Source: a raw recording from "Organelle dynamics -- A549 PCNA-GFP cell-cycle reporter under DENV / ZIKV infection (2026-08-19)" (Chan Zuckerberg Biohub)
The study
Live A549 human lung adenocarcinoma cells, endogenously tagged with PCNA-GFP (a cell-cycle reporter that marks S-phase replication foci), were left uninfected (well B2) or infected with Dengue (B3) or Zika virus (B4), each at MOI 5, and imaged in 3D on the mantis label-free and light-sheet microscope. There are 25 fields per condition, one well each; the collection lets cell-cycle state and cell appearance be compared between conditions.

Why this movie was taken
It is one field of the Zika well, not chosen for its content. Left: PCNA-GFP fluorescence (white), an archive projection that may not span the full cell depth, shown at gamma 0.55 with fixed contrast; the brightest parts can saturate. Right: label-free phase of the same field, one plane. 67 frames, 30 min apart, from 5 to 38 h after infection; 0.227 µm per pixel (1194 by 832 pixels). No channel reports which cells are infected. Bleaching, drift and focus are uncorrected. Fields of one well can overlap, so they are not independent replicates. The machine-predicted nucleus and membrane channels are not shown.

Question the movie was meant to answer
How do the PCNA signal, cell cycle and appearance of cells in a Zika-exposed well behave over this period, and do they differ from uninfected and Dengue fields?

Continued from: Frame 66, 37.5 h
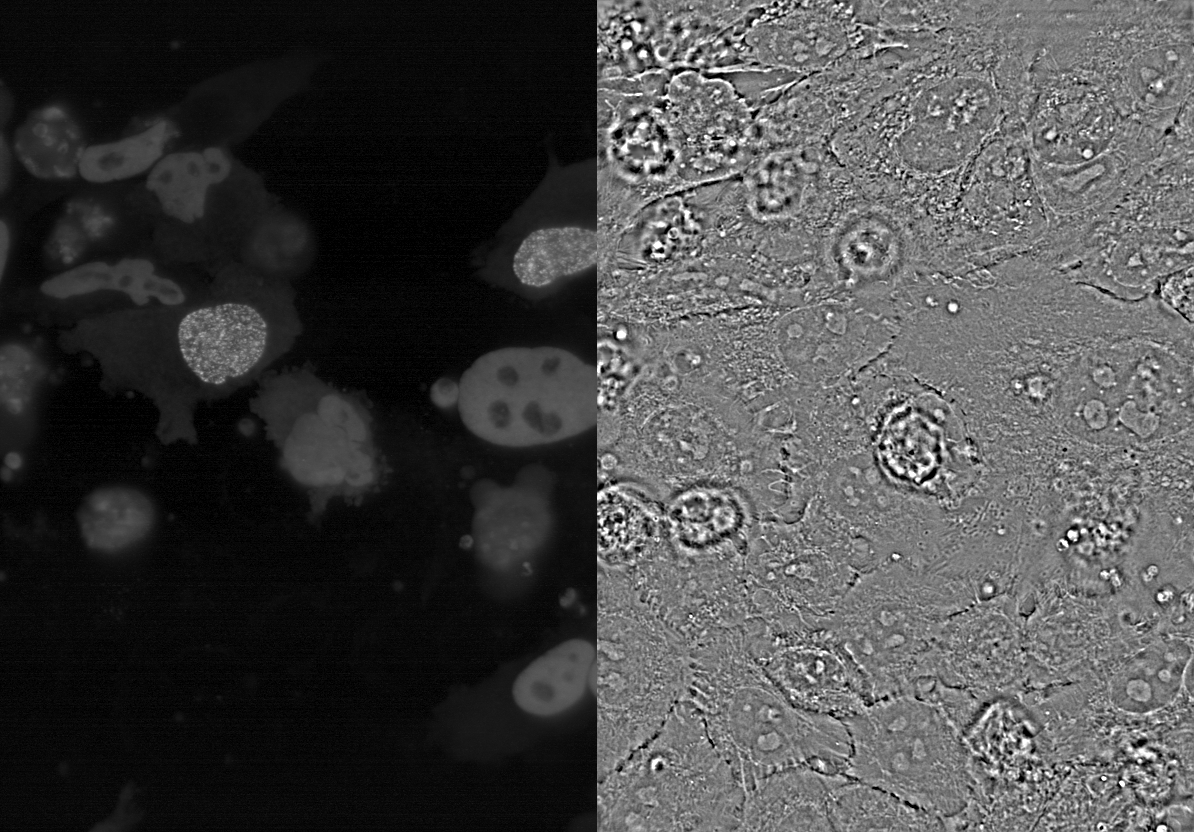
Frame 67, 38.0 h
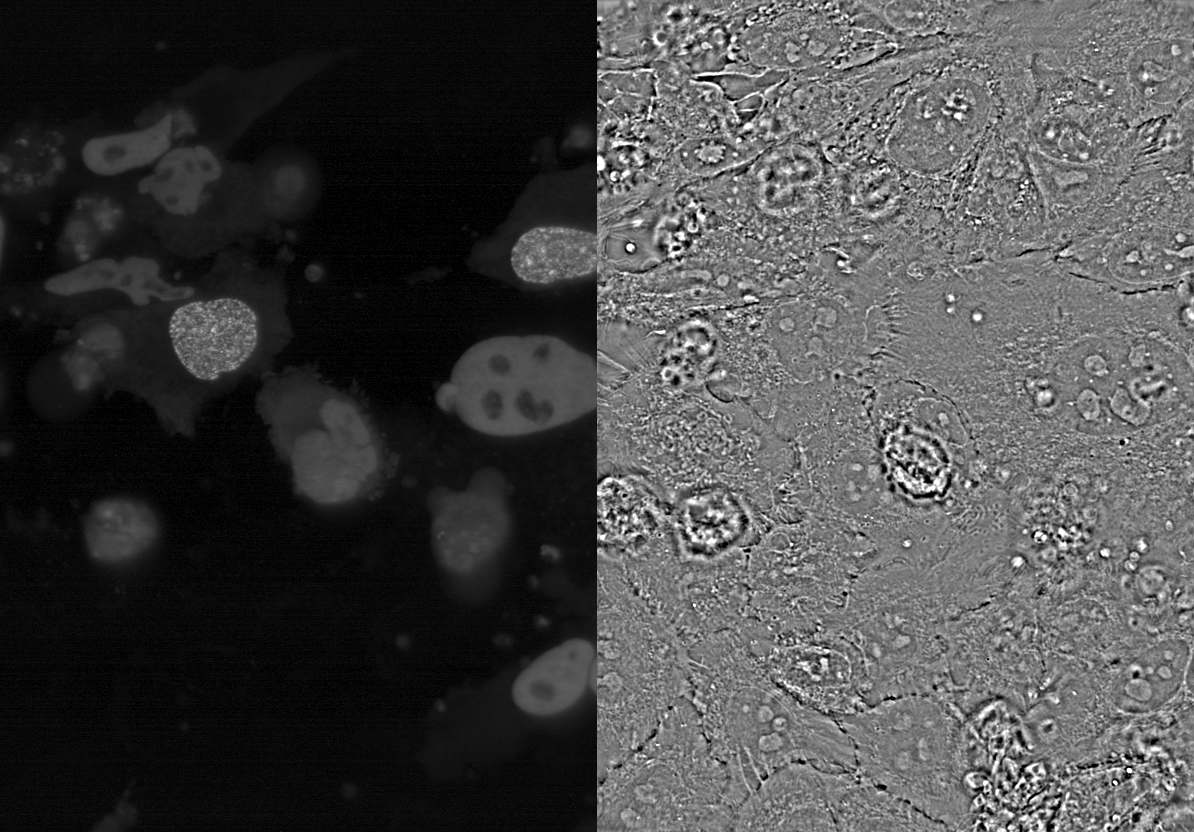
The field ends with replication continuing among corpses. The right-edge nucleus, about 12 h into S, now has larger bright clusters among its fine foci, suggesting mid-to-late S; the other, at about 10 h, still has dense foci. Neither is unusual for this field, since the left-hand and central nuclei earlier took about 13 and 14 h.

The central flat cell still holds its nucleus and its sister's refractile corpse within what looks like one ruffled outline. This modestly favours engulfment, but neither full enclosure nor digestion is shown. In the upper-left cluster, a clumpy apoptotic body has broken into scattered points, and another corpse has shifted inward, so corpses are loosely attached. The long-blebbing cell remains hazy and granular.

The large even nucleus still shows no S phase or mitosis, so long arrest, perhaps senescence, is likely. Linking any of this to Zika needs the uninfected and Dengue fields and an infection marker.

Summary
These A549 cells show their cell-cycle stage through PCNA, which gathers at replication sites, returns to the nucleoplasm when copying ends, disperses at mitosis and is reimported by daughters. The population was asynchronous at 5 h and kept cycling throughout. S-phase foci were fine at first, then merged into fewer clusters that mostly vanished within about 30 to 60 min (near 9, 14.5, 18.5, 21 and 26 h). Clamp unloading as the last domains finish probably explains this. Cells followed from S through G2 divided about 2 to 4.5 h later (near 12, 17.5, 20.5 and 31 h), but one that finished S near 21 h probably blebbed at 27.5 h without dividing. Two nuclei replicated for about 13 and 14 h, and a third still had foci after about 16 h when it left the field. PCNA-positive cells fragmented or clumped at 16.5, 17.5, 23.5, 28 to 29, 32 to 32.5 (two cells) and 34.5 h, and one blebbed at 22 h. PCNA-dark cells broke up at 24, 31, 35.5 and 36 h. By 38 h two nuclei were still replicating among corpses, one corpse perhaps being engulfed by its own sister. Of the two large even nuclei, one died at 23.5 h and the other never visibly replicated or divided.

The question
This movie answers it partly. S entry (10.5, 13.5, 26 and 28 h), S completion (9 to 26.5 h) and mitosis (5 to 31 h, with a PCNA-dark cell probably dividing near 37 h) all continued, which argues against a complete cycle block. Appearance worsened: refractile, granular or blebbing texture covered about 1 to 3% of the field before 17 h and about 16% at 38 h. By the same measure, three uninfected fields stayed at about 5% or less throughout, one other Zika field rose from 2% to about 31%, and one Dengue field rose from 11% to about 27%. Corpse accumulation therefore differs from the uninfected fields examined and is shared with Dengue, although the uninfected fields were sparser, each condition is a single well and the measure does not count deaths. Long S phase does not separate them: two nuclei in uninfected fields also replicated for at least 15 h. Other work found that RIG-I signalling protected A549 cells from Zika-induced apoptosis after low-dose infection [PMC7349056], so death is not an automatic outcome. Without an infection marker, no individual death can be assigned to Zika.

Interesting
First, the surviving large even nucleus grew from about 395 to 575 µm² in projected area between 5 and 26 h, roughly 45%, without an S-phase focus pattern. Prolonged arrest or senescence, perhaps with extra DNA, is likely; flattening could also enlarge it. An uninfected field holds a similar nucleus, about 400 µm² and even for all 33 h, so this state does not require Zika. DNA content, p21 and lamin B1 staining would test it.

Second, the sisters born near 18 h both lost nuclear PCNA while flat, with different fates. One went from a nucleus about three times brighter than its cytoplasm to near parity between 23.5 and 26 h and was still there at 38 h; the other swelled a nuclear bud, leaked at 32 h and blebbed within 30 min. Fragile envelopes after a faulty division are possible, with moderate confidence for leakage and low confidence for its cause. Leakage alone evidently does not kill at once. Imaging histone, lamin and a caspase reporter could establish the order.

Third, two early deaths struck cells during S phase, one still with foci and one whose foci had faded within 3 to 4 h of S entry without reaching late clusters. Replication stress, light damage or infection could each contribute. Deaths in PCNA-dark cells show that the reporter is not required. Scoring death blind in phase, with γH2AX, viral antigen and reduced-light controls, would help.

